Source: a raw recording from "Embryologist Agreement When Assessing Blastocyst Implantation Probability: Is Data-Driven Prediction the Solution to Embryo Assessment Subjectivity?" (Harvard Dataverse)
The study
The deposit holds 143 time-lapse recordings, each of one human IVF embryo. Its spreadsheets show that embryologists and a model graded the videos for implantation probability, and that three embryologists also scored the embryos. There are no treatment or control groups.

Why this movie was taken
It is one recording of the collection, made so that embryos could be assessed from video; it was not chosen for any particular event. One living embryo lies in a round culture microwell of a time-lapse incubator (EmbryoScope-type, inferred). Grey is label-free transmitted light at one focal plane, with no marker; the large bright ring is the well wall. There are 471 frames, about 15.0 min apart (slightly uneven), from 1.3 h to 118.8 h on the instrument's clock; frames 100, 200, 300 and 400 are 26.0, 51.0, 76.0 and 101.0 h. Clock zero is not stated (inferred: insemination). No stimulus or treatment is recorded; insemination method, culture conditions, grade, outcome and pixel size are not given. Made from a compressed MP4, shrunk to 360 px, corner labels blanked, one fixed contrast, no registration. Abrupt whole-field changes of position, focus or brightness are probably instrumental or from handling. Structures out of focus may be missed.

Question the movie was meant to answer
How does this embryo change over the recording, when, and what can an observer judge from it about its implantation probability?

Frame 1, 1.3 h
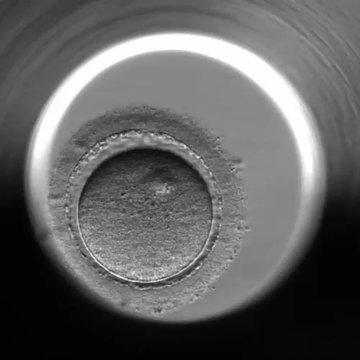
The system is a single human egg, presumably just inseminated, at the start of about five days of preimplantation development. It is one large cell with granular cytoplasm and a smooth, round, unfurrowed cortex. Two shells surround it: a narrow inner band with a beaded outer edge, and a broader, rough-surfaced coat. I read these as a perivitelline space containing granular material and the zona pellucida, although a two-layered zona is possible. No cumulus cell mass remains, so the egg has been stripped, which fits ICSI but does not prove it.

In human embryos generally, sperm entry restarts meiosis. The second polar body is extruded, two pronuclei form and break down, and cleavage begins at about a day. Maternal stores drive the first divisions until the embryonic genome takes over around the 4- to 8-cell stage. Compaction then leads to a blastocyst with trophectoderm and inner cell mass. The recording tests whether this embryo keeps that schedule, divides evenly and cavitates, all of which inform implantation estimates without determining them.

At 1.3 h, no pronuclei or clear polar body are resolved in this plane, so fertilization cannot be confirmed. The off-centre refractile patch is probably clustered organelles or an inclusion.

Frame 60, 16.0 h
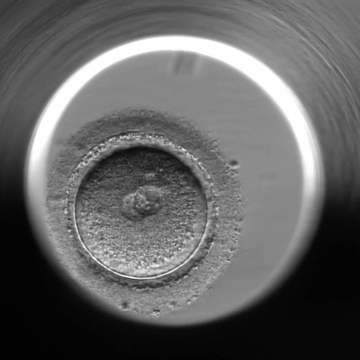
The egg is now fertilized: by 16.0 h two pronuclei lie pressed together near its centre, most likely one maternal and one paternal, which fits normal 2PN fertilization. A faint central disturbance at 8.8 h becomes a recognisable pronuclear outline by 11.1 h. The pronuclei then enlarge, and two overlapping outlines are clear by 16.0 h. Small round bodies, probably nucleolar precursors, cluster where the pronuclei meet.

In other human zygotes, the sperm aster's microtubules and dynein draw the pronuclei together, while DNA replicates inside them. The same transport probably explains the granule-poor cortical rim that appears by 11.1 h, as organelles withdraw inward. The refractile patch spreads and largely fades after 6.3 h, which favours clustered organelles over a fixed inclusion.

The egg narrows slightly until about 6 h, then partly recovers; cortical contraction or a focus change could explain this. No second polar body is resolved. The timing is ordinary, but says little yet about implantation.

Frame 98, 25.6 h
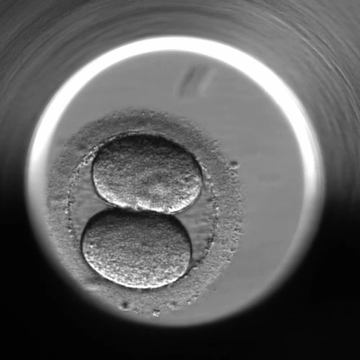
The zygote has completed its first mitosis: it starts to lengthen at 25.1 h, a furrow indents both flanks at 25.3 h, and by 25.6 h there are two similarly sized blastomeres, with no obvious fragments in this plane. The pronuclei stay pressed together through 22.5 h while their nucleolar precursor bodies become larger and more distinct, probably by fusing. Both then vanish within one 15-minute step, by 22.8 h, the expected sign of envelope breakdown at mitotic entry, when CDK1–cyclin B disassembles the lamina. About two and a half hours separate breakdown from furrowing. The spindle is not visible; an actomyosin ring probably drives the furrow that splits the lengthened cell across its axis.

The granule-poor rim has also faded by 23.0 h, so organelles have probably spread back outward, which would help share mitochondria between the daughters.

The blastomeres now bulge across the former inner band to its beaded edge, supporting the reading of that band as perivitelline space inside the zona. Prompt, even cleavage is favourable but weak evidence for implantation; nuclei are not yet clear enough to count.

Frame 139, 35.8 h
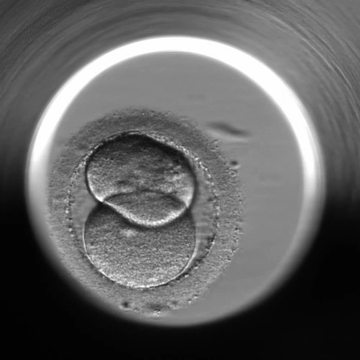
The embryo spends this interval as two cells, in the long second cell cycle, and seems to be entering its next division at the end. Soon after cleavage the blastomeres settle against each other: by 27.3 h their outlines overlap, most at 29.1 h and less afterwards. The lens between them is one cell lying partly over the other, not a third cell. Cortical relaxation and adhesion after cytokinesis, within the confining zona, probably drive this tilting.

A round nuclear outline with small inner bodies becomes clearest at 34.0 h in the blastomere farther from the well centre, beside a refractile patch that is probably clustered organelles. The outline is lost by 35.8 h, consistent with envelope breakdown, although a focus shift could also hide it. The other blastomere has meanwhile lengthened, and its outer side has flattened, perhaps anaphase elongation or early furrowing.

About ten hours without further cleavage argues against abnormally rapid division and fits the usual human two-cell duration, a modestly favourable sign.

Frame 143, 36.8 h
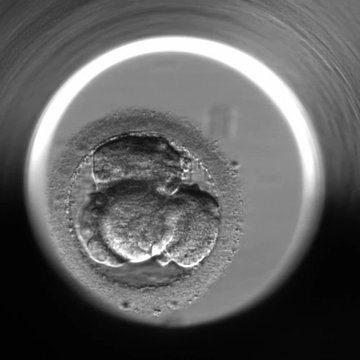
The embryo goes from two cells to probably four within about an hour, its blastomeres dividing one after the other. The blastomere that had lengthened cleaves first: by 36.0 h a deep cleft separates two daughters, supporting the earlier reading of anaphase elongation or early furrowing. One daughter lies over the undivided sister, which remains rounded through 36.3 h. By 36.5 h this sister has a sharp notch in its outer margin and has drawn away from the zona; two lobes are distinct by 36.8 h, though the overlying cell hides whether abscission is complete.

An equatorial actomyosin ring probably drives each furrow. The roughly half-hour lag suggests that the two cell cycles are closely matched, a favourable sign.

Small rounded bodies now appear beside the late-dividing cell, in its cleft and between blastomeres. They could be cortical blebs, which often retract after cytokinesis, or newly shed fragments; only persistence would count against the embryo.

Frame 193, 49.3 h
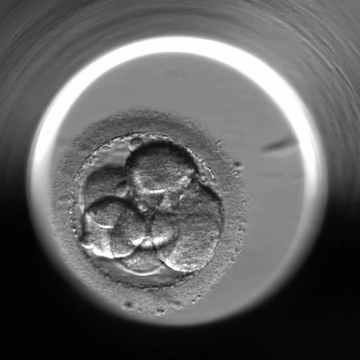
The embryo completes the four-cell stage, rests in it for about ten hours, then enters its third round of cleavage by 48.8 h. By 38.8 h three rounded blastomeres and a fourth, partly hidden behind them, pack in a roughly tetrahedral arrangement, usual when the two second-cleavage planes are crossed. Most of the small bodies seen at 36.8 h have gone, favouring transient cortical blebs over fragments. One persists beside the hidden cell and a small cluster persists between the upper blastomere and the zona, so limited fragmentation is likely.

The arrangement barely changes through 47.3 h, presumably while the cells replicate DNA and, in human embryos generally, begin major genome activation.

The large front blastomere is still whole at 48.3 h, has two broad lobes at 48.8 h, and is replaced by several rounded bodies by 49.3 h. New bodies also appear above and beneath it, where the hidden cell lay, so that cell has probably divided too. The upper blastomere sheds blebs from 48.5 h. Mitotic blebbing, fragmentation or an uneven, even multipolar, division could each explain the smallest pieces. The right-hand cell has also lengthened, perhaps preparing to divide, so the cell count is uncertain. Timing remains ordinary; lasting unevenness or fragments would lower the implantation estimate.

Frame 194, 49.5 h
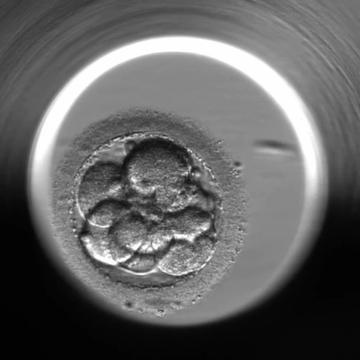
The right-hand blastomere divides within this single 15-minute step, so the third cleavage round has now spread to probably a third of the four cells. Its lengthening at 49.3 h was therefore probably anaphase elongation. By 49.5 h a deep, crooked cleft separates an elongated upper body from a rounded lower one, and the cell's upper margin has drawn away from the zona, leaving small bodies in the gap.

A contractile actomyosin ring probably drove this cleft. Fine creases radiate across the neighbouring front body, as expected where a contracting cortex puckers surplus membrane, though tightly packed small blebs could look similar. The lower daughter is itself notched, and an irregular granular lobe now lies beneath the still large, rounded upper blastomere, the one cell that still looks undivided. These could be mitotic blebs, fragments or extra furrows.

The close timing of these divisions is favourable, but the pieces are unequal and overlapping, so neither eight cells nor fragmentation can be scored until the cortex relaxes.

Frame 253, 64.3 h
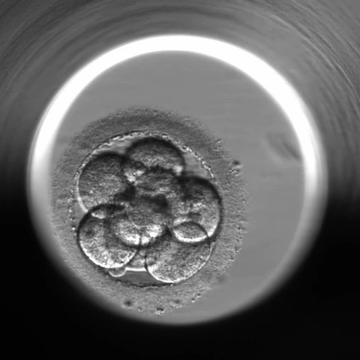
The embryo completes its third cleavage round by 52.0 h, then rests at about eight cells for the next 12 hours. The large upper blastomere has been replaced by two overlapping cells, so it too has divided. The ragged lobes and most creases have smoothed into broad, rounded outlines. This favours transient mitotic blebbing over heavy fragmentation at 49.5 h, as cortical actomyosin tension relaxes after cytokinesis. The lens-shaped areas beside the lower cells are overlaps, not extra blastomeres; one deep cell is mostly hidden, so the count remains approximate.

From 52.0 to 64.3 h the cells barely rearrange and show no clear further division. They are probably replicating DNA and relying increasingly on their own genome, as human embryos generally do at this stage. Their boundaries stay sharp, so compaction has not begun, which is not late. A small body persists between the upper cells and a bleb-like one lies at the lower edge by 64.3 h, suggesting limited fragmentation. Roughly eight fairly even cells is a favourable sign.

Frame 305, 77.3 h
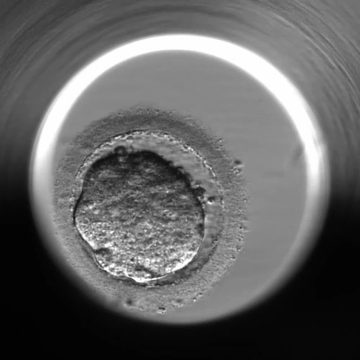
The embryo goes through a fourth round of cleavage and then compacts into a morula. The round opens between 66.5 and 66.8 h, when the lower-left blastomere splits into smaller rounded bodies. The upper right cell follows by about 68.3 h and the lower right one by about 69.5 h, so the eight or so cells divide over roughly three hours; overlap prevents a count.

By 70.8 h cells on the side facing the widening perivitelline space are flattening together. Compaction then spreads unevenly: boundaries fade there by 73.0 h, while two cells on the opposite side stay rounded through 75.0 h. By 77.3 h these too have joined, giving one nearly smooth mass drawn away from much of the zona. In human embryos generally, rising cortical actomyosin tension pulls cells together, with E-cadherin holding the contacts. The cells have not fused; their flattened borders simply lose contrast.

Small bodies along the outer surface are probably excluded fragments, fitting the limited fragmentation noted earlier, though tiny excluded cells are possible. Prompt, apparently nearly complete compaction is favourable; cavitation is the next test.

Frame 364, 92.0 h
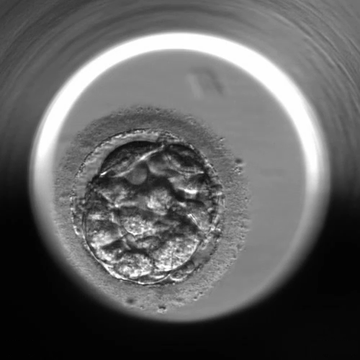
The embryo has begun turning from a morula into an early blastocyst, with fluid probably opening spaces between its cells. First the compacted mass is reshaped by cells that briefly stand out from it. A cell bulges from one flank from about 80 h, is a distinct rounded body at 81.0 h, is cleft by 81.3 h and lies flat again by 83.0 h. Two rounded cells then stand out at the lower edge from about 83.8 h, and another body projects at the top by 84.8 h. All are drawn back in by about 87 h, so mitotic rounding, supported by the cleft, or brief local loosening fits better than lasting decompaction.

Between 87.0 and 89.5 h the granular interior breaks into distinct cells separated by smoother, clearer areas. By 92.0 h these are sharper, and a clear, rounded pocket lies beneath an upper cell. The smooth outer contour favours internal fluid over loss of adhesion, although vacuoles remain possible. In mammalian embryos generally, Na⁺/K⁺-ATPase draws water inward behind tight junctions, and small lumens merge into one cavity.

No single blastocoel or inner cell mass is distinguishable, and the zona is not visibly thinned. Small bodies remain outside, supporting excluded fragments. Cavitation starting by about 90 h is favourable; expansion is the next test.

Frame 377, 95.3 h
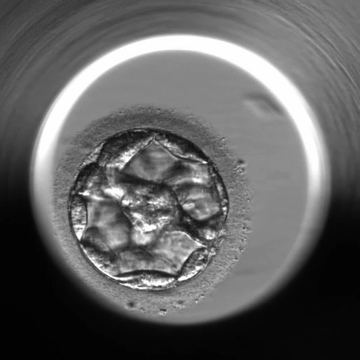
The embryo becomes a fluid-filled blastocyst in about three hours. The pocket under the upper cell enlarges first, by 93.0 h. A clear space opens along the right flank by 93.8 h, then spaces open along the lower side and left flank by 94.8 h, and by 95.3 h fluid surrounds a central granular clump. Several cells border each space, which favours intercellular fluid over the vacuoles I left open. The order fits separate lumens growing and probably merging, although partitions that may be out-of-focus cells still cross the cavity.

The embryo has widened by roughly 15% and now fills the perivitelline space. Ion-driven water uptake is probably raising pressure behind sealed junctions, stretching the outer cells into flat plates against the zona: the emerging trophectoderm. The clump may be inner cell mass seen face-on, but bridging cells could look similar.

Rapid expansion before 96 h is favourable, although a few hours are too short to show that the epithelium can hold its fluid. The few, broad trophectoderm cells and unresolved inner cell mass cannot yet be graded.

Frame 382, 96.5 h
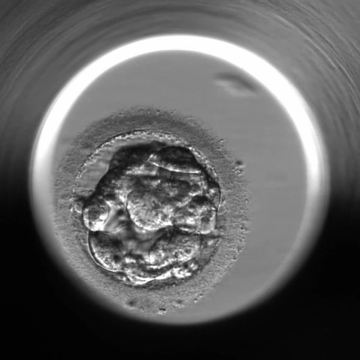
The young blastocyst collapses: its cavity loses most of its fluid, and the outer cells recoil from the zona. Loss probably begins by 96.0 h, when a narrow gap opens along the upper left flank, but most occurs in the single step from 96.3 to 96.5 h. The embryo's diameter falls by roughly 13% from its fullest, equivalent to about a third of its volume if near-spherical, the stretched trophectoderm cells thicken and round up, and only a small cavity remnant persists.

Such speed fits a junctional leak, with elastic and actomyosin tension expelling fluid. Cells round up on the right and lower flanks at 96.0–96.3 h; in mouse blastocysts, mitotic rounding can loosen tight junctions and trigger collapse, possibly here too, though rounding could equally follow pressure loss. The zona stays closed, so this is not hatching.

The central clump shifted toward the right flank beforehand, perhaps as inner cell mass. Pooled studies link spontaneous collapse to lower ongoing pregnancy rates, but several count only losses of at least half the volume or trophectoderm separation of at least half its surface [PMC10546075]; prompt re-expansion would show that the epithelium can reseal.

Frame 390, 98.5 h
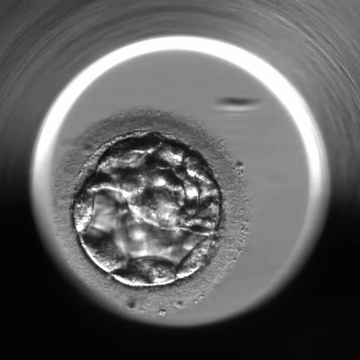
The blastocyst reseals and refills within two hours, so the leak behind the collapse was transient. The cavity remnant below the central clump is already growing by 96.8 h and is a clear lumen by 97.3 h. A side pocket then enlarges beside it until, by 98.5 h, the two look nearly continuous. Diameter recovers by roughly 8–10%, and the gap under the upper left zona closes last, nearly gone by 98.5 h. Emptying came mostly in one 15-minute step, whereas refilling is gradual, as expected if fluid escapes through an opened junction but returns by ion pumping.

The left flank cell flattens from a ball into a plate and the lower cells broaden, so renewed pressure is probably restretching the trophectoderm. The clump now borders the cavity along a sharp edge, supporting an inner cell mass. However, clear spaces also open among the upper right cells, so part of it may be bridging or overlying trophectoderm.

Prompt recovery softens the concern about collapse, but the zona is not visibly thinned.

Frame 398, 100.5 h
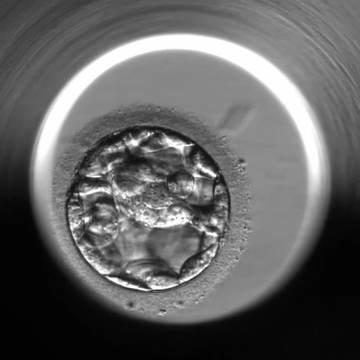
The blastocyst keeps inflating and now begins to stretch its zona. Its diameter grows by roughly 8%, probably passing its pre-collapse size, and the upper-left gap closes. The zona's outer edge hardly moves while its inner edge is pushed outward, thinning the coat modestly on both flanks and below. This first visible thinning fits ion-driven fluid uptake behind a resealed trophectoderm, with no new leak.

Fluid also opens the upper right region: small clefts at 98.8–99.5 h become broad clear spaces by 100.3 h, crossed by thin walls. The granular clump now has fluid along several sides and keeps its sharp lower border, so an inner cell mass seen partly face-on is more likely, although stretched bridging cells remain possible.

Beside the left flank cell, a small round body appears at 99.5 h and becomes a larger outlined sphere by 100.5 h; another stands near the upper right space. Mitotic rounding, a bleb or a vacuole could each explain them. Sustained expansion is favourable.

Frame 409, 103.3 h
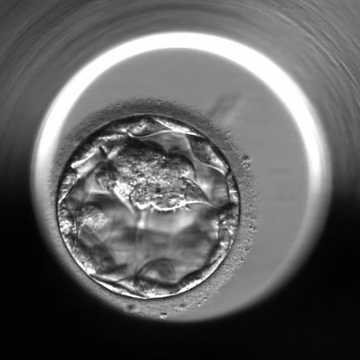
The blastocyst becomes fully fluid-distended, and its inner cells gather into a coherent clump. Its diameter grows by roughly 11% with no collapse, equivalent to about 40% more volume if it is near-spherical. The zona's outer edge advances much less than its inner edge, so the coat thins further, though it stays closed.

From about 101.8 h the partitions below the clump fade, and by 102.8 h one broad blastocoel remains, as expected when pumped fluid merges lumens and pulls bridging cells apart. Tapered processes still run from the clump toward the wall at 103.3 h. They are probably stretched remnants of old contacts, like the cytoplasmic strings seen in other blastocysts. The compact, knobbly mass now makes an inner cell mass the likeliest reading. Outer cells are flatter, fitting trophectoderm under tension.

The left sphere loses its outline by 102.3 h, leaving a granular patch; the upper-right body becomes a lobe of the clump, favouring a cell over a vacuole. Continued expansion with a distinct inner cell mass is favourable.

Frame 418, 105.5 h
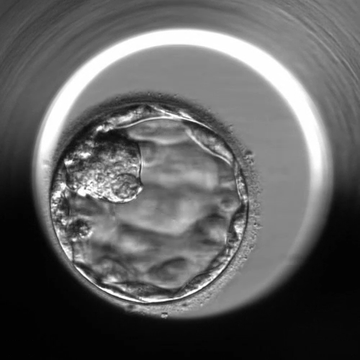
The inner cell mass draws back to one side of the blastocyst and compacts, setting the embryonic pole. Its tapered process toward the right wall, present at 103.3 h, is gone one 15-minute step later at 103.5 h, when the clump has already recoiled well away from that wall. So fast a release probably let stretched cells spring back. The clump then moves more gradually toward the upper left wall, its knobbly lobes merging into a rounded mass by 104.8 h. Trophectoderm cells along the upper right hold their places, so the clump moved relative to the wall rather than the embryo rotating. Cortical tension and adhesion probably pull the inner cells together. The smooth cavity-facing edge could be that tensed surface or a thin covering cell; it does not show hypoblast.

A lower strand persists through 104.8 h, then fades, supporting the earlier reading of stretched contacts. The blastocyst widens by roughly 8% without collapse, thinning the closed zona further. A compact, eccentric inner cell mass is favourable; trophectoderm cell number remains uncertain.

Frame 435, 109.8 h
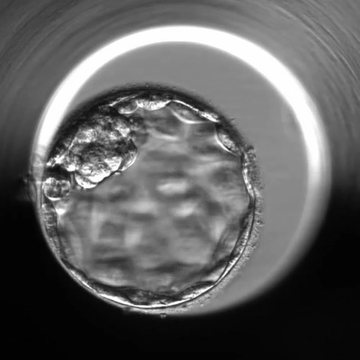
The blastocyst keeps expanding while its inner cell mass spreads along the wall. Smoothest at 107.0–107.8 h, the mass splits into lobes by 109.0 h. A tiny body below it at 108.3 h and a pointed process at 109.0 h are transient. By 109.8 h it is a lower, knobbly mound of distinct cells. Inner-cell divisions and shifting cortical tension are probable causes, and this weakens a lasting smooth cover.

The trophectoderm is probably proliferating too: one long upper-right plate at 108.3 h is replaced by two domed cells at 109.0 h, which sit farther apart by 109.8 h, as after mitosis. Most of the protruding left-flank cells draw back toward the wall, but one beside the inner cell mass rounds into a sharp sphere by 109.5 h, perhaps entering mitosis.

Diameter grows roughly 8–9% without collapse, further thinning the zona. From about 105.8 h, as the left flank comes up against the well wall, a small outlined body appears in the wall's bright band. It is most likely the embryo's edge distorted by the curved wall: similar bodies lie at and beyond the wall beside another embryo of this collection from the egg stage on. Early herniation or debris is less likely, and no breach is resolved, so hatching is not shown. Continued growth is favourable.

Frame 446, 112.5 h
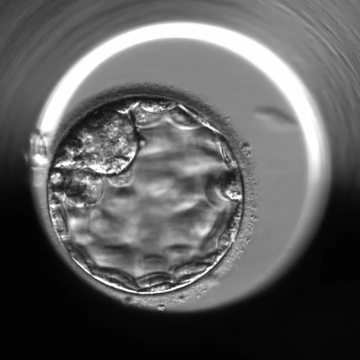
The blastocyst partly collapses a second time, then refills, which interrupts the steady growth noted through 109.8 h. Its diameter falls by roughly 15% between 109.8 and 110.8 h, mostly after 110.3 h, and stays near its minimum until about 111.3 h. Somewhat under half is regained by 112.5 h, again fast out and slow back, as expected for a transient junctional leak followed by ion pumping. The proportional loss, nearly 40% of volume if near-spherical, is as large as at 96.5 h; a broad cavity survives because the blastocyst started much larger.

At 110.8 h the trophectoderm briefly leaves the lower-left zona; the gap closes by 111.3 h without re-inflation, so the zona itself recoils elastically and thickens. Trophectoderm cells dome inward as tension drops. The inner cell mass rounds into a sharp-edged mound. The sphere already present beside it before the fall is joined by further swollen bodies there and on the right flank; these could be mitotic cells or blebs.

The outside body stays at the well wall as the embryo retracts, which further argues against herniation. Resealing is favourable, but pooled studies tie reduced live birth to multiple rather than single collapses [PMC10546075], so the repeat tempers the estimate.

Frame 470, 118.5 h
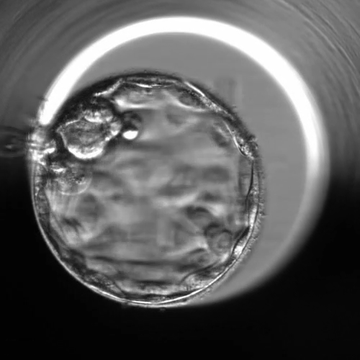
The blastocyst completes its recovery and expands past its pre-collapse size, so its trophectoderm has resealed again. Diameter grows by roughly 15% over six hours without further collapse, probably through continued ion pumping, and the zona thins to a narrow coat. The swollen right-flank cell flattens by about 116.5 h as wall tension returns. The one beside the inner cell mass stays rounded throughout, too long for mitosis.

The inner cell mass remains active: a small body beneath it swells into a sphere by 113.0 h, holds through 114.5 h and is gone by 115.5 h, when a fine tether ends in a droplet. Lobes then bud, and from about 117 h bright droplets come and go at several places on its edge and beside the rounded cell. By 118.5 h the clump is roughly a quarter narrower and sharp-edged, with one droplet still beside it. Repeated budding with shrinkage raises the possibility that inner cells are dying or being shed, but compaction or a focus change could also explain it.

The outside feature changes shape from step to step and now reaches past the well wall, where the embryo cannot grow. This fits distortion by the wall against which the embryo presses, and no breach is resolved. Full expansion is favourable; the shrinking clump and past collapses add caution.

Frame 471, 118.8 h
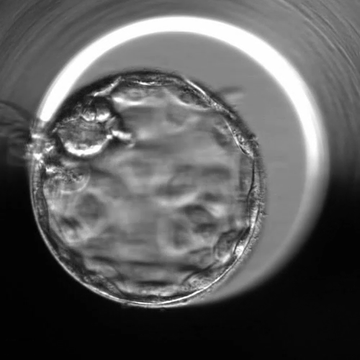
The inner cell mass is still reshaping its surface as the recording ends, while the blastocyst around it holds its volume. Within 15 minutes the refractile droplet beside the clump is replaced by a short, bright process joined to its edge, with a faint rounded tip. A similar process with a faint tip stood there at 118.0 h, before the droplet appeared, so one attached bleb or cell protrusion probably changes shape or tilts through the focal plane, rather than a cell being shed. Two small lobes are now clearly separated at the clump's wall-facing side. Its main body stays about the same size, so shrinkage is not continuing over this step.

The trophectoderm remains stretched against the thinned zona, showing no new leak. The outside feature changes from a narrow oval to a broad, faint arch beyond the well wall in one step, as expected of distortion by the wall and not of a growing hernia; hatching is not shown.

Overall, orderly cleavage, timely cavitation and full expansion favour implantation; two collapses, limited fragmentation and a small, restless inner cell mass temper that estimate, and the outcome is unknown.

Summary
A human zygote partitions its cytoplasm, joins its cells into a sealed epithelium, then pumps fluid inward to form a blastocyst. Two pronuclei were clear by 16.0 h and vanished between 22.5 and 22.8 h. Cleavage gave two cells by 25.6 h, probably four by 36.8 h and about eight by 52.0 h. Blebs during the third round mostly smoothed away, as expected when actomyosin tension relaxes. A further round began at about 66.8 h, and compaction was nearly complete by 77.3 h, leaving small bodies outside the mass.

Fluid spaces appeared by about 90 h and expanded by 95.3 h. Most of the cavity emptied by 96.5 h, then refilled within about two hours, probably through junctional leak, resealing and ion pumping. By 103.3 h a broad blastocoel faced a coherent inner cell mass, which retracted to one side by 105.5 h. A second collapse at 109.8–111.3 h, proportionally as large but leaving a broad cavity, was followed by full expansion. By 118.8 h the trophectoderm stretched against a thin zona, and the inner clump was small and changing shape.

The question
The movie answers how and when the embryo changed clearly, but implantation probability only partly. Favourable signs are two pronuclei (16.0 h), an even first cleavage (25.6 h), about eight fairly even cells (52.0–64.3 h), compaction (77.3 h), rapid cavitation (95.3 h) and full expansion (118.5 h). Cautions are the uneven bodies at 49.3 h, limited fragmentation, collapses at 96.5 and 110.8 h, and the small inner cell mass at 118.8 h. Pooled studies found lower live birth after multiple, but not single, collapses, with varying definitions [PMC10546075]; the losses here, roughly 35–40% of volume, fall short of the 50% some require. I judge the embryo favourable with reservations. One focal plane prevents firm cell counts and trophectoderm grading. Chromosome content, endometrial state and outcome are unknown, so no probability can be calculated or checked.

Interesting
1. Both collapses were fast and both refills slow. Cells rounded just before the first, and a rounded cell stood beside the inner cell mass before the second, so mitosis may have opened junctions. I am confident of the kinetics, but unsure of the cause. Live DNA and junction labels with a dextran tracer, in donated research embryos, could test it.

2. Tapered processes linked the inner cell mass to the wall at 103.3 h; one was gone by 103.5 h, with the clump already recoiling. These may be tension-bearing contacts whose release helps position the mass. In another cohort, cytoplasmic strings went with higher live birth [PMC9366165]. Later shrinkage with budding droplets could mean compaction, cell loss or focus change. Retraction is well supported; its cause is not. Laser cutting of strands, membrane and death reporters, and z-stacks would distinguish these ideas.

3. A changing body lay at the well wall beside the left flank from about 105.8 h, and by 118.8 h an arch extended beyond the wall. It is most likely the embryo distorted by the curved wall: another embryo of the collection shows such bodies at its wall from the egg stage. Herniating trophectoderm or debris is less likely, and hatching is not shown. Moving the embryo off the wall, or z-stacks with zona and membrane labels, would settle it.

